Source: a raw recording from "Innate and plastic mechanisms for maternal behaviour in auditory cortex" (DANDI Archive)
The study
The authors image calcium in excitatory or inhibitory neurons of the auditory cortex of female mice while playing pure tones, recorded pup distress calls, or calls morphed to be faster or slower. They ask how much of the cortex's sensitivity to pup calls is innate, and how experience with pups and oxytocin shape it.

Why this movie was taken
It is one of many recordings made before and after co-housing with a mother and litter. This virgin female was still pup-naive (baseline). Calls with changed intervals between syllables were played; the session name suggests morphs of call 71b, but sound times are not stored. Two-photon imaging in vivo, one grey panel: excitatory neurons carry a calcium indicator (type not recorded) and brighten as calcium rises with firing. The clip runs 59.14 s (232 frames, about 3.9 per second), from raw frames 1405-1638 of 2020. A 3-frame running mean (0.8 s) blurs fast changes; contrast is fixed, gamma 0.7. Motion and bleaching are not corrected. Scale is not recorded; the picture may be rotated or mirrored. The excerpt was not chosen for its content and may be uneventful.

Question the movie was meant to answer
Do excitatory neurons in a naive virgin's auditory cortex change in brightness while tempo-morphed pup calls are played, and if so, which cells and when?

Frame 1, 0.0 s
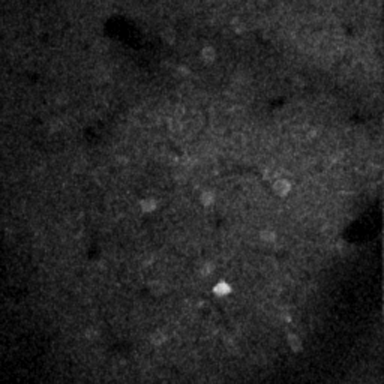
Excitatory neurons of this virgin's auditory cortex sit at rest for the most part, their cell bodies only slightly brighter than the haze of labelled dendrites and axons (neuropil) around them. When such a neuron fires, voltage-gated channels admit calcium, the indicator binds it and the soma brightens, then dims over a second or so as pumps clear the calcium and the indicator releases it. Sound reaches these cells through the auditory thalamus and through local and long-range cortical input, while inhibitory interneurons, not labelled here, keep firing sparse. The experiment asks whether a pup-naive circuit already responds to distress calls, and whether altered syllable timing changes that response.

A few somata show a brighter rim around a dimmer centre, as expected when indicator fills the cytoplasm but not the nucleus. Dark, cell-free patches are probably blood vessels, which carry no indicator. One compact soma far outshines the rest and lacks a dark nucleus; a stubby point suggests the base of a dendrite. It may be firing strongly, or it may be an overfilled, unhealthy cell with indicator in its nucleus and chronically high calcium. One frame cannot separate these: a fall in brightness would favour activity, steady brightness the second.

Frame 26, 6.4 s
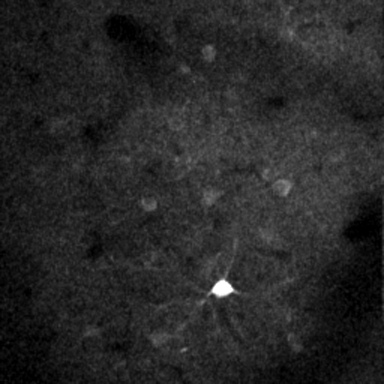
Single excitatory neurons fire in turn while most neighbours stay quiet. The bright soma dims over the first 4 s, then flares by 6.4 s, with dendrites lit well out from the cell body. This strongly favours a living, spiking cell over an overfilled one; at 0 s it was probably still clearing calcium from an earlier burst. The lit dendrites suggest that back-propagating spikes opened calcium channels along them, though synaptic or dendritic calcium entry could add to the signal.

A second neuron, ring-shaped with a dark nucleus, had already flared with its dendrites by 1.0 s and faded to near baseline over about 5 s. That is slower than the second or so suggested earlier, from continued spiking, slow indicator or both. A third, a distant ring-shaped soma, more than doubles in brightness between 4.1 and 4.9 s and then fades over about 2 s. Near the bright cell, a process with a small hot spot rises at about 0.6 s and again, more strongly, at 2.8 s, perhaps belonging to a cell mostly out of focus. Such staggered firing fits sparse cortical activity; without sound times, evoked and spontaneous firing cannot be separated.

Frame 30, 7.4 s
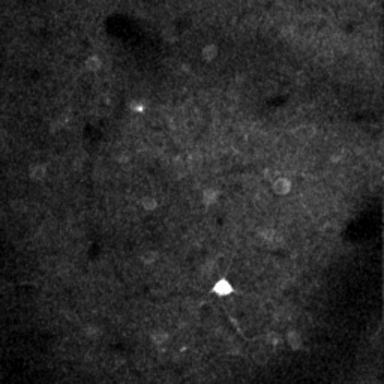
Much of the field brightens together here while the tissue begins to shift, so most of this second's changes cannot be read as single cells firing. The neuropil rises to about 12% above its usual level at 7.4 s, and several faint ring-shaped somata emerge with it at scattered sites from about 6.9 s, while a process far from them fades. A shared input reaching many axons and dendrites could do this, as neuropil signals sum the activity of many processes (PMC5519560). Vessel shadows brighten in proportion, though, so movement is at least as likely. The bright neuron keeps its soma at the display's ceiling but loses most of its lit dendrites, as expected while calcium clears.

A thin, beaded process that appears below the bright neuron does not seem to be one of its own branches. It bends toward a small soma farther off, and the two brighten together from about 7.2 s, so a second cell is probably starting a calcium transient. Another candidate is a compact spot, much smaller than a soma, that appears at 6.9 s and brightens about fivefold by 7.4 s. It may be an active dendrite in cross-section or the edge of a firing cell. A later fade while the surrounding cells stay in view would favour a calcium transient.

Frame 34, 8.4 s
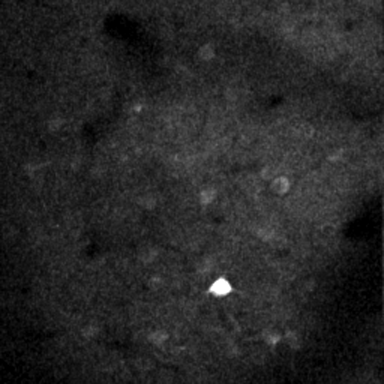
The small soma at the end of the beaded process completes its rise and starts to fade, although the tissue is also drifting. Its cell body roughly doubles in brightness between 7.2 and 7.9 s and then dims, while its process peaks near 7.7 s and has lost more than half of its rise by 8.4 s. A soma and process rising together, with the thin branch fading first, fit one neuron firing briefly. The field-wide brightening is over by about 8.4 s, and the ring-shaped somata that emerged around 7 s fade with it; a faint soma far from the bright neuron gives way to a short streak, perhaps a process at a neighbouring depth.

The bright neuron's upper dendrite is nearly gone by 8.4 s, while its soma broadens and stays at the display's ceiling. Calcium clearance may dim the dendrite, but does not explain the new outline, so drift contributes. The compact spot fades steadily over the second. A calcium transient fits, but the nearest ring-shaped soma disappears too, so the test set earlier is not met. Two other somata stay visible throughout without a clear flare, so nothing here suggests a shared response to a call.

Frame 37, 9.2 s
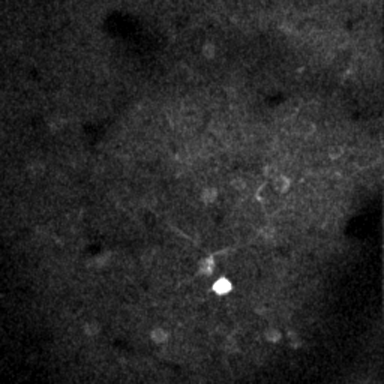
A second excitatory neuron, right beside the bright one, is probably starting a calcium transient, though the optical plane is still drifting through the tissue. Its soma, barely above the neuropil at 8.4 s, brightens in each frame to 9.2 s, unevenly and strongest along one edge. A thin process meeting that edge, probably its dendrite, appears by 8.7 s and sharpens. Several other somata stay visible without comparable brightening, which favours local calcium entry, as spikes would cause. Against this, the bright neuron changes from a triangular to a rounder profile and loses its side processes, and new faint somata and processes enter view, so refocusing may add to the rise.

A hooked process with a hot spot also emerges near a steady ring-shaped soma between 9.0 and 9.2 s; it could be an active dendrite or one newly in the plane. The earlier compact spot has gone, which still does not separate calcium clearance from drift. A fade of the new soma while its outline holds would support firing.

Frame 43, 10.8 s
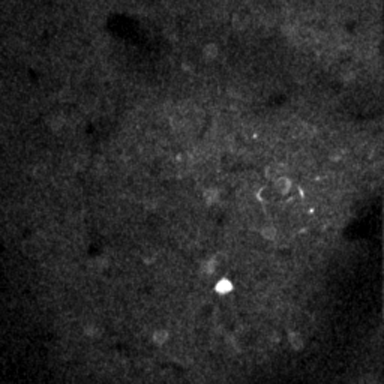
Fine processes, probably dendrites, light up around the ring-shaped soma, and they do so in two waves rather than one. The hooked process on one side of it strengthens from 9.2 s, peaks at about 10.2 s and is already dimming at 10.8 s. Several compact spots and short segments then appear together from 10.2-10.5 s, and the brightest two, on the soma's other side, strengthen by 10.8 s. The spots could be branches of one neuron crossing the optical plane, lit by back-propagating spikes or a dendritic calcium event; the hook's earlier peak suggests a separate source. The ring-shaped soma stays in view without a matching flare, so the parents are probably cell bodies at another depth. Nearby somata hold their places, favouring calcium entry, though a faint soma beside the hook disappears, so drift may contribute.

The bright cell's neighbour peaks by about 9.5 s and then fades. Its dendrite is almost gone by 10.0 s while the soma dims more slowly, consistent with faster calcium clearance from thin processes. Its edges also blur, so firing is supported but not proven. Nothing yet suggests a population-wide response to a call.

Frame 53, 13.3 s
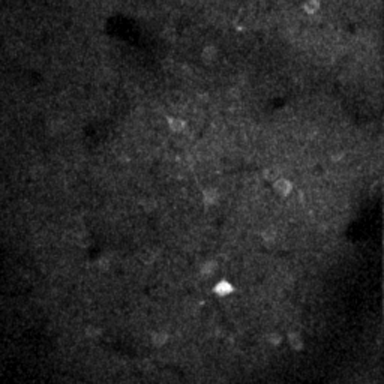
Three more excitatory cell bodies probably fire in turn, and the bright neuron is at last losing calcium. The small soma with the beaded process, faint again at 10.8 s, flares a second time, peaks near 11.8 s with its thin process lit, then fades over about 2 s. The soma next to it stays in view without a matching flare, making this one of the clearer calcium transients so far. Two distant somata rise from about 12.5 s: one peaks at 13.1 s at roughly three times its resting brightness, while the other, with a process, is still rising at 13.3 s. Their separate time courses favour firing over one shift bringing both into the plane.

The bright neuron largely falls below the display's ceiling by 13.3 s, probably as pumps clear calcium after its burst, though its changing outline means drift may contribute. Beside the ring-shaped soma, the hook is almost gone by 11.5 s, while the two segments on the other side last to about 12.8 s. This strengthens the case for separate sources. No event here recruits the field as a whole.

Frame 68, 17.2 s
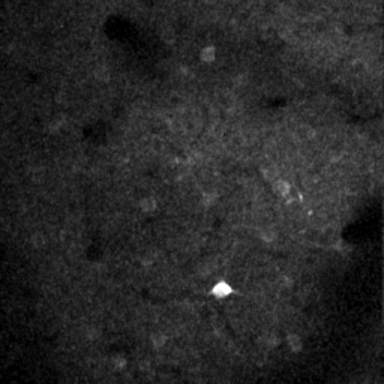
The distant ring-shaped neuron that flared at 4.9 s fires again. Its soma, nearly lost in the neuropil at 15.4 s, brightens by 15.9 s, peaks near 16.4 s and is dimming at 17.2 s. Most other somata hold steady during the rise, favouring calcium entry in this cell alone. The distant soma with a process that was rising at 13.3 s peaks near 13.8 s and fades within about 1 s, as after a transient, and the soma beyond it decays on its own earlier course.

Beside the steady ring-shaped soma, the same two segments seen at 10.8 s reappear faintly at 13.8 s, vanish, then return together at 17.2 s. Lighting up together repeatedly suggests branches of one neuron. The hook on the soma's other side stays dark, so it probably belongs to something else. The bright neuron's soma returns largely to the display's ceiling and its side dendrites reappear, so its dimming at 13.3 s was not a lasting decline; renewed spiking is the simplest explanation. Other somata and processes also emerge at 17.2 s, but the field has hardly moved, so a shift is not needed to explain them.

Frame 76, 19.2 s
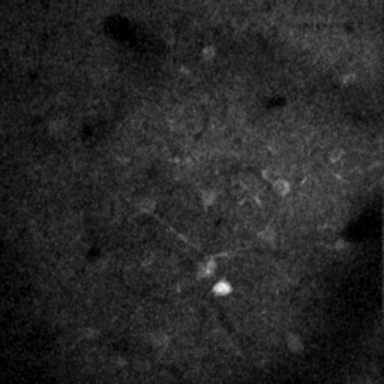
Two excitatory neurons fire about a second apart. The first lies beside the large dark patch, probably a vessel. Its soma triples in brightness to a peak at 17.9 s, with a long process, probably a dendrite, clearest at 17.4-17.9 s and fading ahead of the soma, as expected if thin branches clear calcium faster. Neuropil around it brightens too, so the activity is local but not confined to one cell. The two segments beside the ring-shaped soma nearly vanish by 17.9 s; that soma rises by only about 15%, peaking at 18.2 s.

Between 18.4 and 19.2 s the bright cell's neighbour doubles in brightness, with one short and one long process lit, the same two branches it showed at 9.2 s. The bright neuron rounds, loses its side dendrites and drops below the display's ceiling, while a chevron of fine branches emerges elsewhere. Yet the field's landmarks stay in place, and its overall pattern does not return to that of 9.2 s. A second transient in the neighbour, lighting the same dendrites, therefore explains this better than refocusing, and makes the 9.2 s event more secure.

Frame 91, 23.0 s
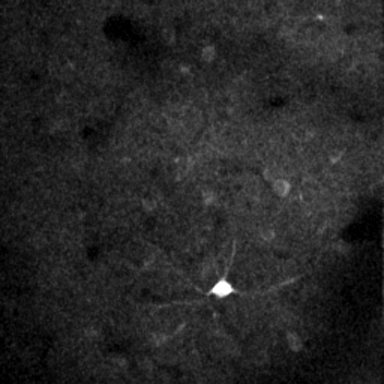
The bright excitatory neuron fires a strong new burst, giving the clearest transient so far. Its soma falls below the display's ceiling and dims from 20.0 to 21.8 s, as expected while pumps clear calcium. It then brightens by 22.5 s and flares by 23.0 s, with dendrites lit on several sides, probably by back-propagating spikes. Several other somata keep their places and brightness during the rise, so refocusing alone is unlikely.

Its neighbour loses its processes by 20.0 s, while the soma fades over the next 2-3 s in a mostly steady field, completing an ordinary transient.

Beside the ring-shaped soma, the same two compact segments as at 10.8 and 17.2 s flash at 22.3 s and nearly vanish by 23.0 s without a somatic flare. They are probably dendritic branches of another cell with brief calcium entry. The neuron by the large vessel brightens modestly at the same moment. It also followed the segments at 17.2 s but stayed dim at 10.8 s, so it is not clearly their parent. The segments precede the burst, but nothing shows a link between them or to a call.

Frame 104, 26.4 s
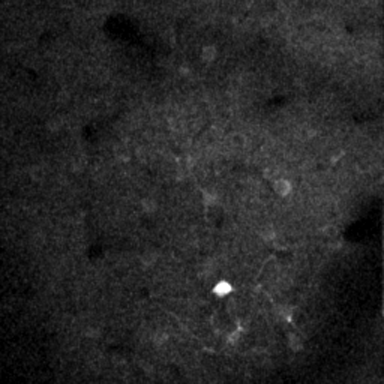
The bright excitatory neuron clears calcium from its dendrites much faster than from its soma. The branches are still lit at 23.6 s, only stubs remain at 24.1 s, and nearly all have gone by 24.6 s. Several other somata hold their places, so clearance explains this better than refocusing: thin branches have more membrane, and so more pumps, per unit volume. The soma remains largely at the display's ceiling while its edges shrink, probably a slower decline partly hidden by saturation.

From 25.9 s, fine processes and hot spots emerge below and beside this neuron. One spot lies on a thin process near a steady soma; a branched patch closer to the bright cell strengthens by 26.4 s, when more segments join. These are probably dendrites with new calcium entry, from one mostly out-of-plane neuron or several. A nearby ring-shaped soma blurs and a more distant soma gains thin processes, so a depth shift may contribute. A fade with the field steady would favour activity.

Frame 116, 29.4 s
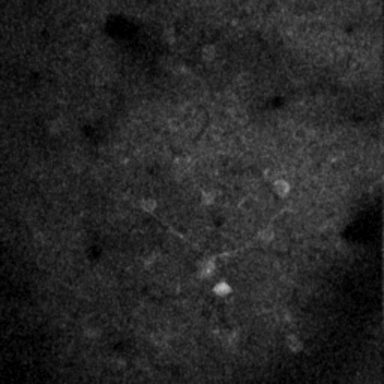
Two excitatory neurons that were active earlier fire again in turn while the bright one clears calcium. The bright soma falls steadily from the display's ceiling to mid-brightness with its dome-like outline nearly unchanged, so pumps removing calcium explain this better than drift. It is still dimming more than 6 s after the burst, far slower than its dendrites. The ring-shaped neuron that had flared at 1.0 s, faint at 27.4 s, brightens by 27.9 s, peaks near 28.4 s and fades by 29.4 s while nearby somata hold steady: a clear, brief transient, much smaller than its first.

The bright cell's neighbour flares at 29.4 s with a long dendrite, already faintly lit at 28.9 s. A second thin process appears beneath the fading ring-shaped soma but points toward the neighbour. It follows the path of the branch lit at 9.2 and 19.2 s, so it is the neighbour's. The bright cell keeps its shape and the field is steady, which favours firing.

The hot spot has nearly gone by 29.4 s and the branched patch has lost about half its rise, again in a mostly steady field, meeting the test for dendritic activity. The staggered firing still shows no shared response.

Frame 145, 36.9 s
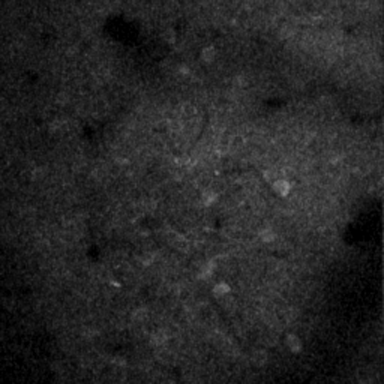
The bright excitatory neuron probably fires briefly once more, then clears its calcium to the lowest level yet. Its soma rebrightens by about half to 30.7 s, then dims steadily to only modestly above the neuropil by 36.9 s. This makes the question raised at 0 s easier to answer: a chronically calcium-loaded, unhealthy cell should not recover this far. Spikes are probably adding little calcium now, so pumps gain ground over about 6 s.

The neighbour's two long processes vanish together by about 30.2-30.7 s, ahead of its fading soma, supporting a shared parent and fast dendritic clearance. The branched patch beyond the bright cell, lit at 26.4 s, relights at 30.7-31.0 s and fades over about 2 s, so the same processes have a second calcium transient. Far from them, a diffuse soma rises and falls between 29.4 and 31 s.

From 35.6 s, a group of fine processes well above the neighbour flashes for about a second, and by 36.9 s the neighbour and its dendrite reappear faintly. The tissue has barely moved up to then, so calcium entry into dendrites is the better explanation for the first, and probably for the second.

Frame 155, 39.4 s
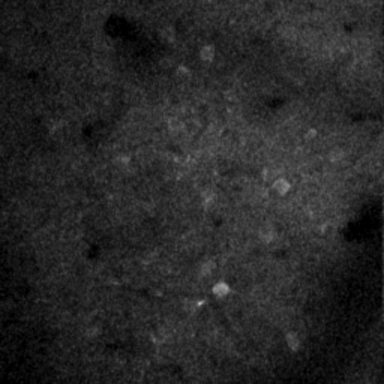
The bright neuron's neighbour completes a brief calcium transient, so its faint reappearance at 36.9 s was probably the start of firing rather than drift. Its soma and curved dendrite peak around 37.4 s. The dendrite has nearly gone by 38.1 s while the soma dims until 39.4 s, the fourth time its thin branches have cleared ahead of the cell body. It brightens against the trend: the whole field, vessel shadows included, dims by about 12% at 37.6 s and recovers by 39 s. The tissue moves slightly at the same time, so a change in imaging conditions is more likely than silenced activity.

The bright neuron regains calcium modestly, its soma brightening in two steps without the widespread dendritic flare of 23 s. A few spikes could do this, though the soma also turns from dome-like to round, so refocusing may contribute. The distant ring-shaped neuron that fired at 4.9 and 16.4 s brightens by nearly half at 38.9 s.

Just beside the bright neuron, a short segment appears faintly at 38.9 s and brightens sharply by 39.4 s. This is probably local calcium entry into a dendrite; it coincides with the bright soma's second step, but no visible link shows that it belongs to that cell. A more distant hot spot fades between 36.9 and 37.4 s. Activity remains scattered, with no shared response.

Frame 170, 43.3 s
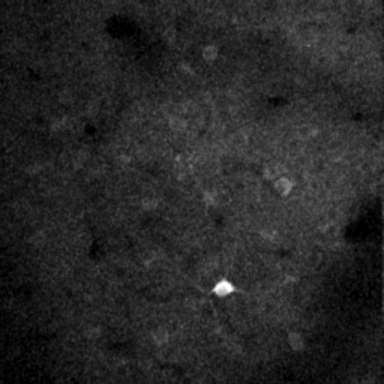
The bright excitatory neuron fires another strong burst. Its soma stays at mid-brightness until 42.0 s, rises slightly by 42.5 s and reaches the display's ceiling by 43.3 s, with dendrites lit on both sides, again probably by back-propagating spikes. Most other somata show no comparable rise, so refocusing cannot explain the flare, although the tissue moves slightly around 41.5-42 s and a distant soma then turns more clearly ring-shaped. The flaring soma now shows a dimmer core beneath a bright rim, probably a nucleus partly excluding indicator; the missing nucleus noted at 0 s may have reflected display saturation or the plane's position.

The short segment beside it peaks at about 39.7 s, dims and is nearly gone by 40.7 s, as after a brief dendritic transient. It does not relight with the burst, which argues against the bright cell as its parent. Yet it rose together with that cell's small increase, and the plane has moved since, so its owner stays uncertain. Several distant compact spots flash at 39.9 s and vanish by 40.7 s, perhaps dendrites or axonal boutons. The ring-shaped neuron that fired at 4.9 and 16.4 s brightens again by almost half, peaking at 41.0 s. The strong burst remains confined to one cell.

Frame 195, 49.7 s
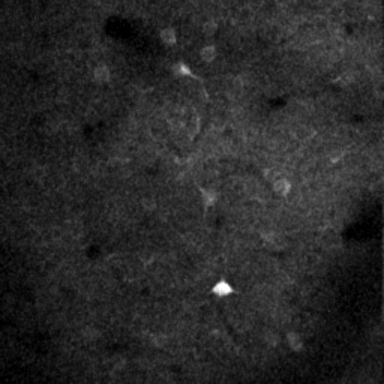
The bright excitatory neuron first clears calcium, then fires its most extensive burst yet. Its soma dims steadily to mid-brightness by 46.6 s, then reaches the display's ceiling by 47.6 s as fine dendrites light up in nearly every direction. Most surrounding somata hold steady, so back-propagating spikes opening calcium channels across the arbor explain this better than refocusing. One soma well beyond its reach brightens by about 40% in the same second with a process of its own, probably a separate cell firing. Nearly all the bright cell's distant branches have gone by 48.6 s, while its soma remains mostly saturated at 49.7 s, repeating the fast dendritic and slow somatic clearance.

By 49.7 s a soma near another dark, vessel-like patch flares about threefold, with a long curving process lit, probably its dendrite. It was quiet until now and is not the cell that fired at 17.9 s, which lies beside a different vessel. Several ring-shaped somata, scattered processes and the neuropil on this side of the field brighten with it. The field's landmarks hold their places, so a local episode of shared activity is at least as likely as a shift in depth. It starts about 2 s after the bright cell's burst; without sound times, nothing ties either to a call.

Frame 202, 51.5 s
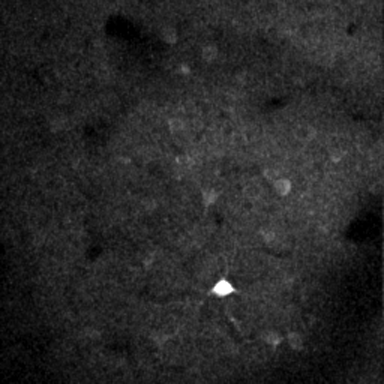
The bright excitatory neuron fires again before clearing the calcium from its last burst. Its soma dims slightly below the display's ceiling by 50.2-50.7 s, then climbs back to saturation by 51.2 s. A thin, branching process above it and its side stubs light up by 51.5 s, probably as back-propagating spikes open dendritic calcium channels. Its last three bursts come about 4 s apart. Repeated sound could pace them, but so could spontaneous bursting, and earlier gaps were longer and irregular.

The small soma beyond the bright cell, which fired at 7.9 and 11.8 s, brightens from 50.7 s, and its beaded process below the bright neuron lights up with it. The two cells are therefore active together here, which a shared input could explain, though a single overlap may be chance.

The neuron near the vessel-like patch loses its long dendrite by about 50.7 s while its soma keeps fading to 51.5 s, which supports a real transient at 49.7 s. A faint soma that rose with it fades too, as expected if the local episode is ending. No field-wide rise accompanies the bright cell's burst.

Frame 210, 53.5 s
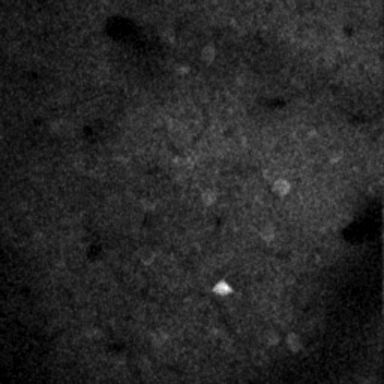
The bright excitatory neuron stops bursting and clears its calcium, again from its branches first. The process above its soma fades by 51.7-52.2 s and the side stubs by about 53.3 s, while the soma leaves the display's ceiling from about 52.5 s and keeps dimming to 53.5 s with much the same outline. Its interior is now unevenly bright, perhaps because the nucleus holds less indicator than the cytoplasm.

The small soma beyond it peaks at about 52.0 s and then fades, while the soma next to it remains, which favours a brief transient. Its beaded process, visibly running all the way to it at 51.7-52.2 s, has lost most of its signal by 52.7 s, again with the thin branch clearing early.

The same two segments beside the steady ring-shaped soma as at 10.8, 17.2 and 22.3 s flash at 51.7-52.2 s and nearly vanish by 52.7 s, once more as a pair and without a somatic flare. Brief calcium entry into branches of one unseen cell, or into an axon, would explain this. Nothing suggests a shared response.

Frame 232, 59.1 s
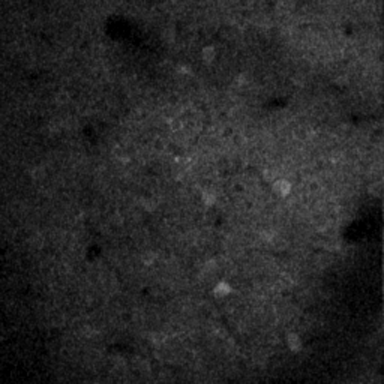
The bright excitatory neuron stays out of its bursting phase, and its pumps lower somatic calcium almost without interruption. Its soma dims over 5.6 s to modestly above the neuropil, with no dendritic flare. A burst about 4 s after the last would have fallen near 55 s, so the rhythm raised at 51.5 s did not continue.

Beside the steady round soma, the familiar pair of segments appears faintly at 54.5 s, flares by 55.3 s and has nearly gone by 56.3 s. The soma barely changes, so this is probably repeated calcium entry into a dendrite or axon of another cell. The bright cell's neighbour then fires a fifth time: its curved dendrite shows from 55.6 s, and the soma peaks near 56.1 s with the same two branches lit. The branches are lost by 57.3 s while the soma fades more slowly, as in its earlier transients. Two compact spots far from it sharpen from 58.1 s, through activity or a depth shift.

Overall, single neurons clearly change brightness at staggered times, but without sound times none can be tied to a pup call.

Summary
Excitatory neurons in this pup-naive auditory cortex fired sparsely and mostly at staggered times. In such neurons, spikes open voltage-gated channels, calcium enters and brightens the indicator, then pumps remove it.

One neuron dominated. It flared at 6.4 s, burst strongly at 23.0 s, probably fired briefly near 30.7 s, then burst at 43.3, 47.6 and 51.2-51.5 s. The larger bursts lit its dendrites, probably through back-propagating spikes. Branches dimmed within about 1-2 s, while the soma took several seconds, as expected from the larger membrane-to-volume ratio of thin processes. By 59.1 s the soma was only modestly above the neuropil, so its calcium was not chronically high.

Several other cells fired more than once. The neighbour gave five transients (9.5, 19.2, 29.4, 37.4 and 56.1 s), always lighting the same dendrites. One ring-shaped soma flared near 1.0 and 28.4 s, another near 4.9, 16.4, 38.9 and 41.0 s, and a small soma with a beaded process near 7.9, 11.8 and 52.0 s. The cell beside the large vessel fired at 17.9 s, and a different cell near another vessel at 49.7 s. Real tissue movement is clearest at 5 s and from 7 to 13 s, with smaller shifts near 37-38 and 42 s; it is not needed to explain the events at 18-19 s.

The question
This movie answers the question partly. Individual excitatory neurons do change brightness: the bright neuron is the clearest case, rising from 22.3 to 23.0 s and from 46.6 to 47.6 s while most other somata held steady. Its neighbour (19.2, 29.4 and 37.4 s), ring-shaped somata (16.4 and 28.4 s) and the neuron near the vessel-like patch (49.7 s) support this.

The movie does not show whether calls caused any of these changes. Sound times are missing and there is no matched silent period. The field brightened as a whole by about 12% at 7.4 s, but vessel shadows rose too, so this cannot be read as a population response; a local rise at 49.7 s involved several cells and neuropil. The movie therefore cannot show tempo preference or an innate response, nor rule them out; the averaging and drift could hide small responses.

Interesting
1. One neuron bursts far more than the others, three times at about 4 s spacing from 43 s, then stops. In another baseline recording of the same field with tempo-morphed calls, the same cell shows four rises 3-5 s apart, between 42 and 55 s of that clip. It could be following repeated sound, bursting intrinsically or be abnormally excitable. The bursts are well supported; the cause of the spacing is open. Align the full recordings with the sound log and silent trials.

2. Two segments beside the steady ring-shaped soma flash together at least five times (10.5-12.8, 17.2, 22.3, 52.0 and 55.3 s) without it flaring, and do so in the other baseline recording too. This could be branches or an axon of one out-of-plane cell, or local synaptic or dendritic calcium entry. Repeated calcium entry into one structure is likely; its parent is unknown. Fast volumetric imaging of sparsely labelled cells could trace it.

3. At 49.7 s one neuron flares while several nearby somata and the neuropil on that side of the field brighten, though landmarks hold still. A shared local input is possible, since neuropil signals sum many axons and dendrites (PMC5519560), but a small depth shift cannot be excluded. Test whether the same group lights up together over all 2020 motion-corrected frames, and whether it does so at fixed delays after calls.

